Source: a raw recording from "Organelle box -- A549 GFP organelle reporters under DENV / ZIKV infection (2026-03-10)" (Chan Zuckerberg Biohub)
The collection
Live A549 human lung adenocarcinoma cells, each well carrying one GFP-tagged organelle marker, were imaged in 3D every 6 h on a spinning-disk confocal, in two uninfected control wells, a dengue-infected well and a Zika-infected well, so that organelles and cell shape can be compared between conditions over time.
This movie: one field of well C3, to which dengue virus was added (dose not given). Left panel: GFP-tagged ACTB, a marker for the actin cytoskeleton, as the archive's maximum projection, which may not span the full cell depth; it is reduced in size and shown with gamma 0.7, and the brightest parts can saturate. Right panel: the same field in label-free phase, reconstructed from brightfield, one plane. There are only 4 frames, at 0, 6, 12 and 18 h after the first frame; filming began a few hours after virus was added. Scale 0.353 µm per pixel. No channel reports which cells are infected. Cells can move, divide or detach unseen between frames. Bleaching, drift and focus are not corrected. Fields of one well may overlap and are not independent replicates. The field was not chosen for what it shows.

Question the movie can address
What, if anything, changes in the GFP-actin signal, cell shape and cell number over 18 h in a well given dengue virus, to be judged against uninfected fields?

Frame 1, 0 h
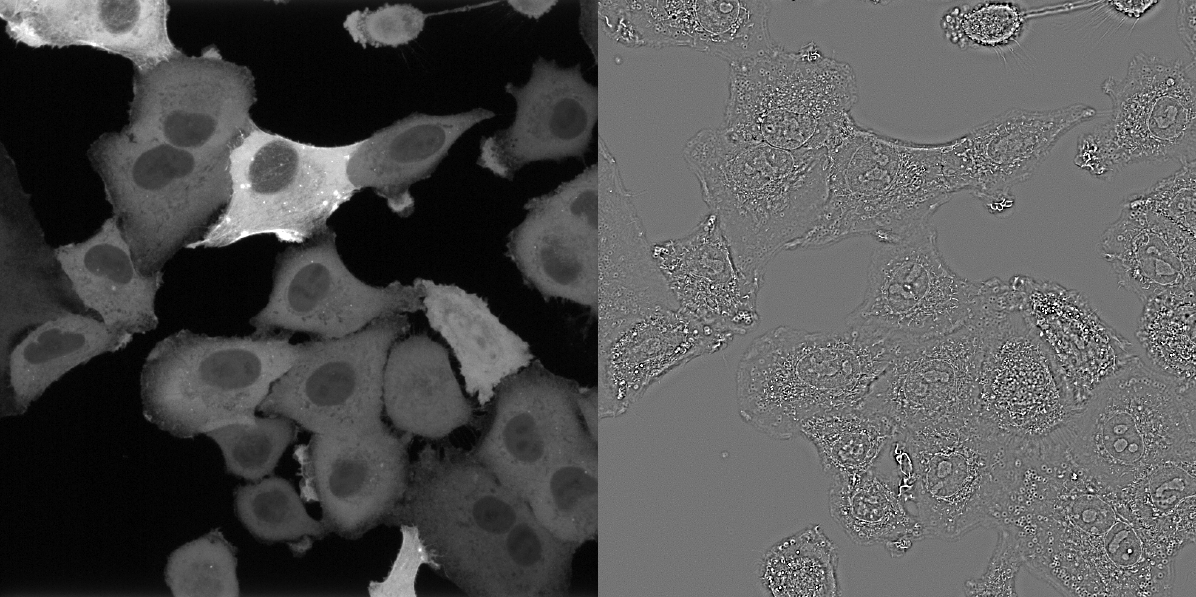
These A549 lung epithelial cells are adherent and spread in loose islands, held in shape by actin that cycles between soluble monomers and filaments. Filaments push out the cell margin, form a contractile cortex and bundle into stress fibres that pull on adhesions. GFP-ACTB reports both pools, so the smooth cytoplasmic signal around darker nuclei in most cells is probably largely unpolymerised actin, with thin filaments lost in it. Expression differs greatly between cells. The brightest cell in the upper island shows fine parallel fibres, some crossing over its nucleus, and bright concave free edges, as expected of a cortex under tension between anchored corners. Its bright spots could be actin clusters or a product of high expression.

Other cells have ruffled or spiky margins. Near the top, a compact cell bearing fine spikes remains joined to a neighbour by a long, thin process, perhaps after retraction or division. A few cells look thicker and granular in phase, with indistinct nuclei in the actin channel. In the brightest of these, at the island's right, GFP is nearly as strong in the nucleus as in the cytoplasm, with faintly darker nucleoli, whereas a typical neighbour's nucleus holds about half its cytoplasmic level. Uninfected fields of this experiment contain cells like it.

Dengue enters by endocytosis and replicates on ER membranes; in endothelial-type cells, infection rearranges actin [PMC2930870]. Virus was added hours ago, but nothing here identifies infected cells, and these varied shapes also occur in the uninfected fields. This is the starting point, not a pre-infection baseline.

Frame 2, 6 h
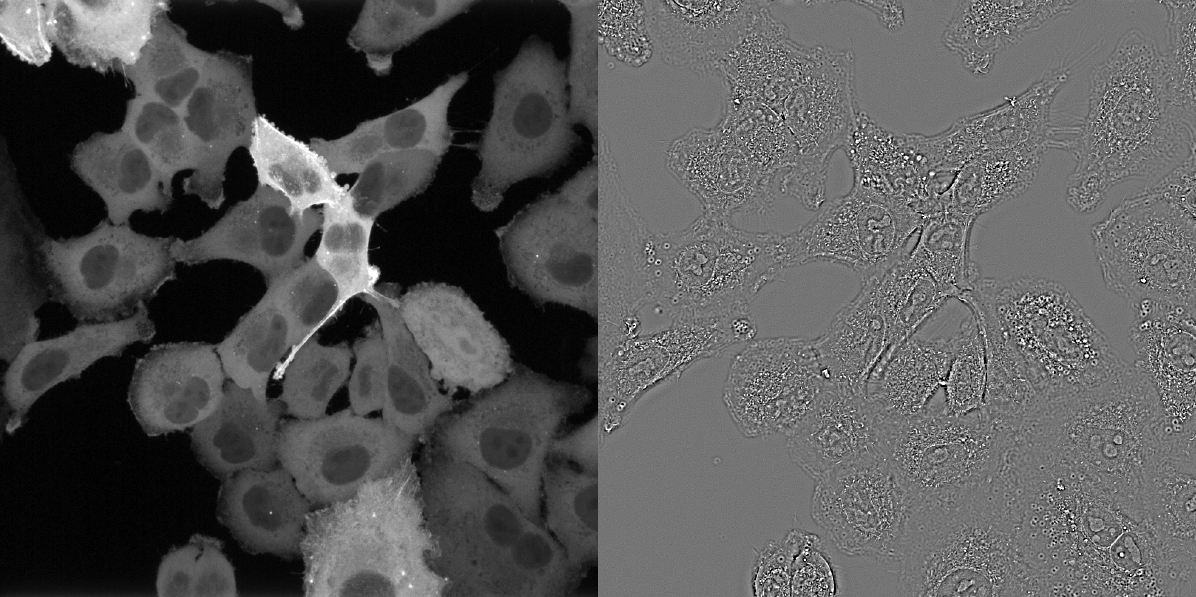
The A549 cells are proliferating and rearranging their islands, with no wave of cell loss: visible nuclei rise from about 25 to the mid-thirties, by division and some entry at the edges. Where one strongly GFP-ACTB-expressing cell lay, two equally bright, smaller cells now touch, probably daughters that inherited its high expression, although mitosis itself fell between frames. The dim neighbour beside them has likewise been replaced by a similar pair. Two thick cells that had indistinct nuclei, one beside the granular cell and one at the lower frame edge, have each given way to two nucleated lobes or small cells separated by a cleft, probably further divisions. The upper-left island also holds more nuclei.

The parallel fibres of the former bright cell are no longer evident. Mitotic rounding normally dismantles stress fibres, so division is a sufficient explanation. The upper bright cell carries small knobs along its edge, perhaps blebs or ruffles, while the lower one extends a thin, actin-rich process about 45 µm long, probably a retraction tail left as the cell body moved. Both have indented or paired nuclei, so incomplete cytokinesis is possible.

The granular cell at the island's right has become broader and rounder, and GFP clearly fills its nucleoplasm around dark nucleoli. None of this is specific to dengue: the uninfected fields also show dividing cells and bright cell pairs.

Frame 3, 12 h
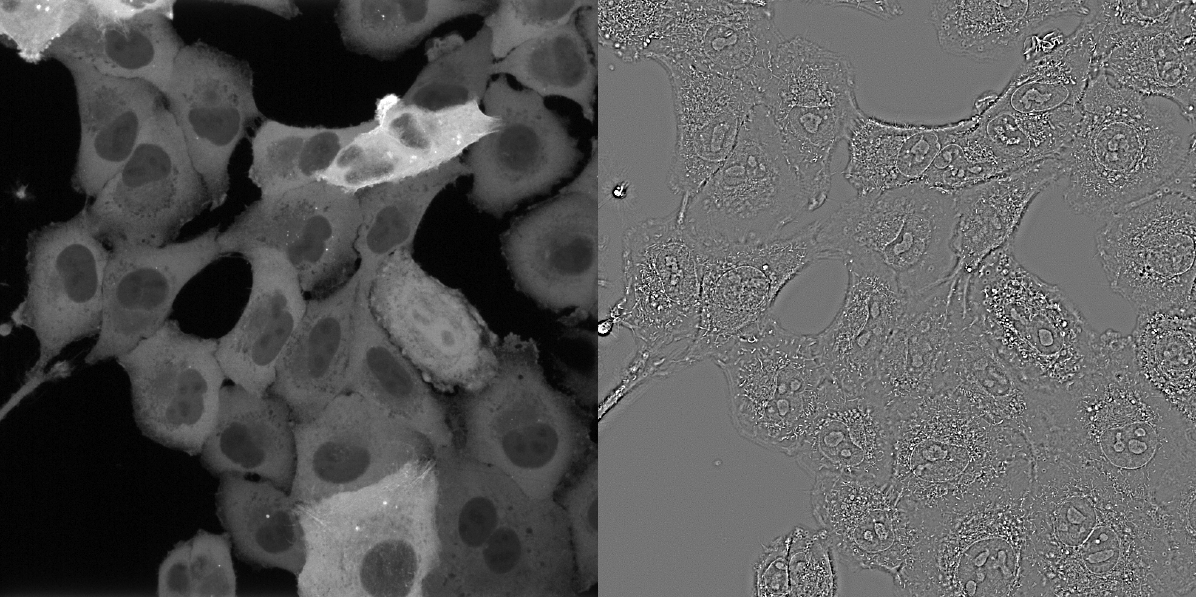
The A549 cells are consolidating their islands: they have spread and slid against one another until cells cover about 72% of the field, up from 64%, leaving one rounded opening and smooth concave free margins, a shape expected of tissue under cortical tension. The uninfected fields fill in over the same interval, so this is ordinary growth and spreading. The two bright GFP-ACTB cells have apparently moved together by about 30 µm to the island's upper edge. Their long thin process is gone, which supports a retraction tail that has since been pulled in or lost. Their shared border is now hard to resolve, and one end holds two nuclei of unequal size, which keeps incomplete cytokinesis open and raises uneven chromosome segregation. A bright knob on the free edge looks folded in phase, probably a ruffle or bleb.

The bright cell at the lower edge of the field has lost its fringe of spikes and shows straighter edges with fine fibres, consistent with flattening and firmer adhesion.

The granular cell remains attached with a ruffled rim. GFP still fills its nucleoplasm but spares the nucleoli. Because this was so from the start and similar cells occur in uninfected wells, it more likely marks a cell state or a handling of the fusion protein than a response developing with infection. There is still no broad cell loss or shared actin collapse.

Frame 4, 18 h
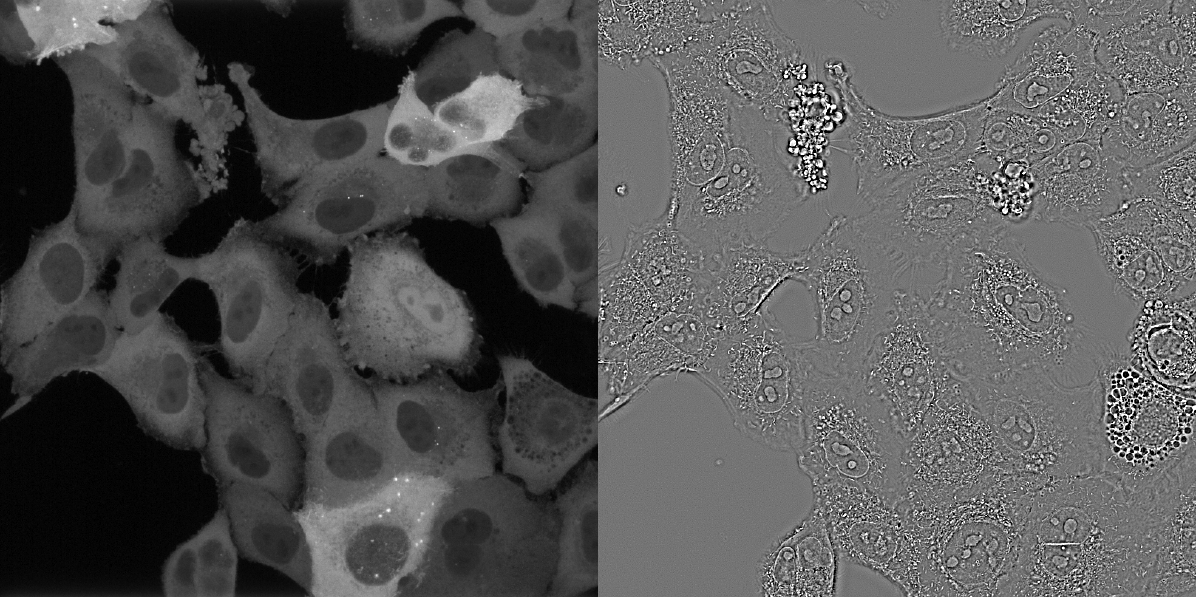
At least one A549 cell has probably died. Where an intact cell lay at the inner edge of the upper-left island, there is now a grape-like cluster of GFP-actin-containing blebs and one nucleus fewer. Actomyosin contraction tearing a dying cell into apoptotic bodies would produce this within six hours. A second refractile cluster, with little matching GFP, may be debris lying on living cells or above the projected depth. At the right edge, one cell is packed with clear vacuoles, mostly 1–3 µm across, that exclude GFP and surround its nucleus. A granular, almost GFP-negative neighbour also has enlarged vacuoles, so two adjoining cells are affected. Swollen ER, endosomes or lysosomes are all possible; Zika virus causes ER-linked vacuolation in myoblasts [PMC7508361], but nothing here shows the origin.

Cells still cover about 72% of the field. Gaps have opened beside the granular cell, with thin strands joining neighbours, and next to the dead cell, while the rounded opening has shrunk. The granular cell has spread and keeps its high nuclear GFP, so it is not simply dying. The two bright cells now show a clear boundary. One holds three small nuclei, each with its own envelope in phase, favouring faulty chromosome segregation over a shared cytoplasm.

Most cells keep smooth actin and intact margins. Neither a disintegrated cell nor such vacuolation appears in four uninfected fields, while another field of this well holds a blebbing cell at 18 h. Dengue is therefore a candidate cause, but with so few cells and no infection marker it is unproven.

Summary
A549 cells hold their islands together with a contractile actin cortex, protruding margins and adhesions, and each cell cycles actin between monomers and filaments. GFP-ACTB reports both pools, so most cells look smooth at every time point. At 0 h the islands were loose, and fine fibres were clear mainly in the brightest cell. By 6 h, pairs of cells lay at several sites where single bright, dim or thick cells had been, probably through unseen divisions, and one bright cell trailed a thin process. By 12 h cells had spread and slid together, closing many gaps and leaving smooth concave margins that suggest tension. At 18 h cover was unchanged, although some gaps had opened and others shrunk. A cluster of GFP-containing blebs replaced what had been an intact cell in the upper-left island, probably after apoptosis, and two adjoining cells at the right edge were vacuolated. The nuclear-bright granular cell stayed attached throughout and spread further. Most other cells kept intact margins.

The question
The movie answers this partly. There is no shared gain, loss or collapse of GFP-actin: the median signal over cells fell about 10% from 0 to 18 h, within the range of four uninfected fields (roughly −14% to +8%), and saturation and projection depth limit finer comparison. Visible nuclei rose from about 25 at 0 h to the mid-thirties at 6 h, then stayed level, although cells cross the field edges. Cell cover rose from 57% to 72%; it also rose in every uninfected field, so growth and consolidation are not dengue effects. What differs is late and rare: the disintegrated cell and the heavy vacuolation at 18 h have no counterpart in those uninfected fields, while a second field of the dengue well holds a blebbing cell at 18 h. This fits early virus damage, but two fields of one well and a handful of cells, without an infection marker, cannot assign it. Preserved shape does not exclude infection: dengue-2-infected A549 cells looked like mock cells at 28 h in another study [PMC3966871].

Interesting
First, the granular cell has unusually strong nuclear GFP sparing nucleoli, present from 0 h and matched by cells in uninfected wells, so it probably does not report infection. It could be nuclear actin accumulation, or free GFP cleaved from the fusion. The signal is clear, its cause is not. Blot sorted cells for free GFP, and stain for endogenous actin.

Second, the bright cells show paired or lobed nuclei at 6 h, unequal nuclei at 12 h and three small nuclei in one cell at 18 h. High GFP-actin may disturb cytokinesis or chromosome segregation, although bright pairs with ordinary nuclei occur in uninfected wells. I am confident of the nuclei, but not of the lineage or cause. Image a histone marker every few minutes in cells sorted by expression.

Third, clear vacuoles, mostly 1–3 µm across, surround the nucleus of one cell and line its GFP-poor neighbour at 18 h. These could be swollen ER, endolysosomes or macropinosomes, from infection or other stress. Vacuolation is clear, but in two cells. Test with ER and LAMP1 markers, dextran uptake and dengue antigen, and compare its frequency across many infected and uninfected fields.

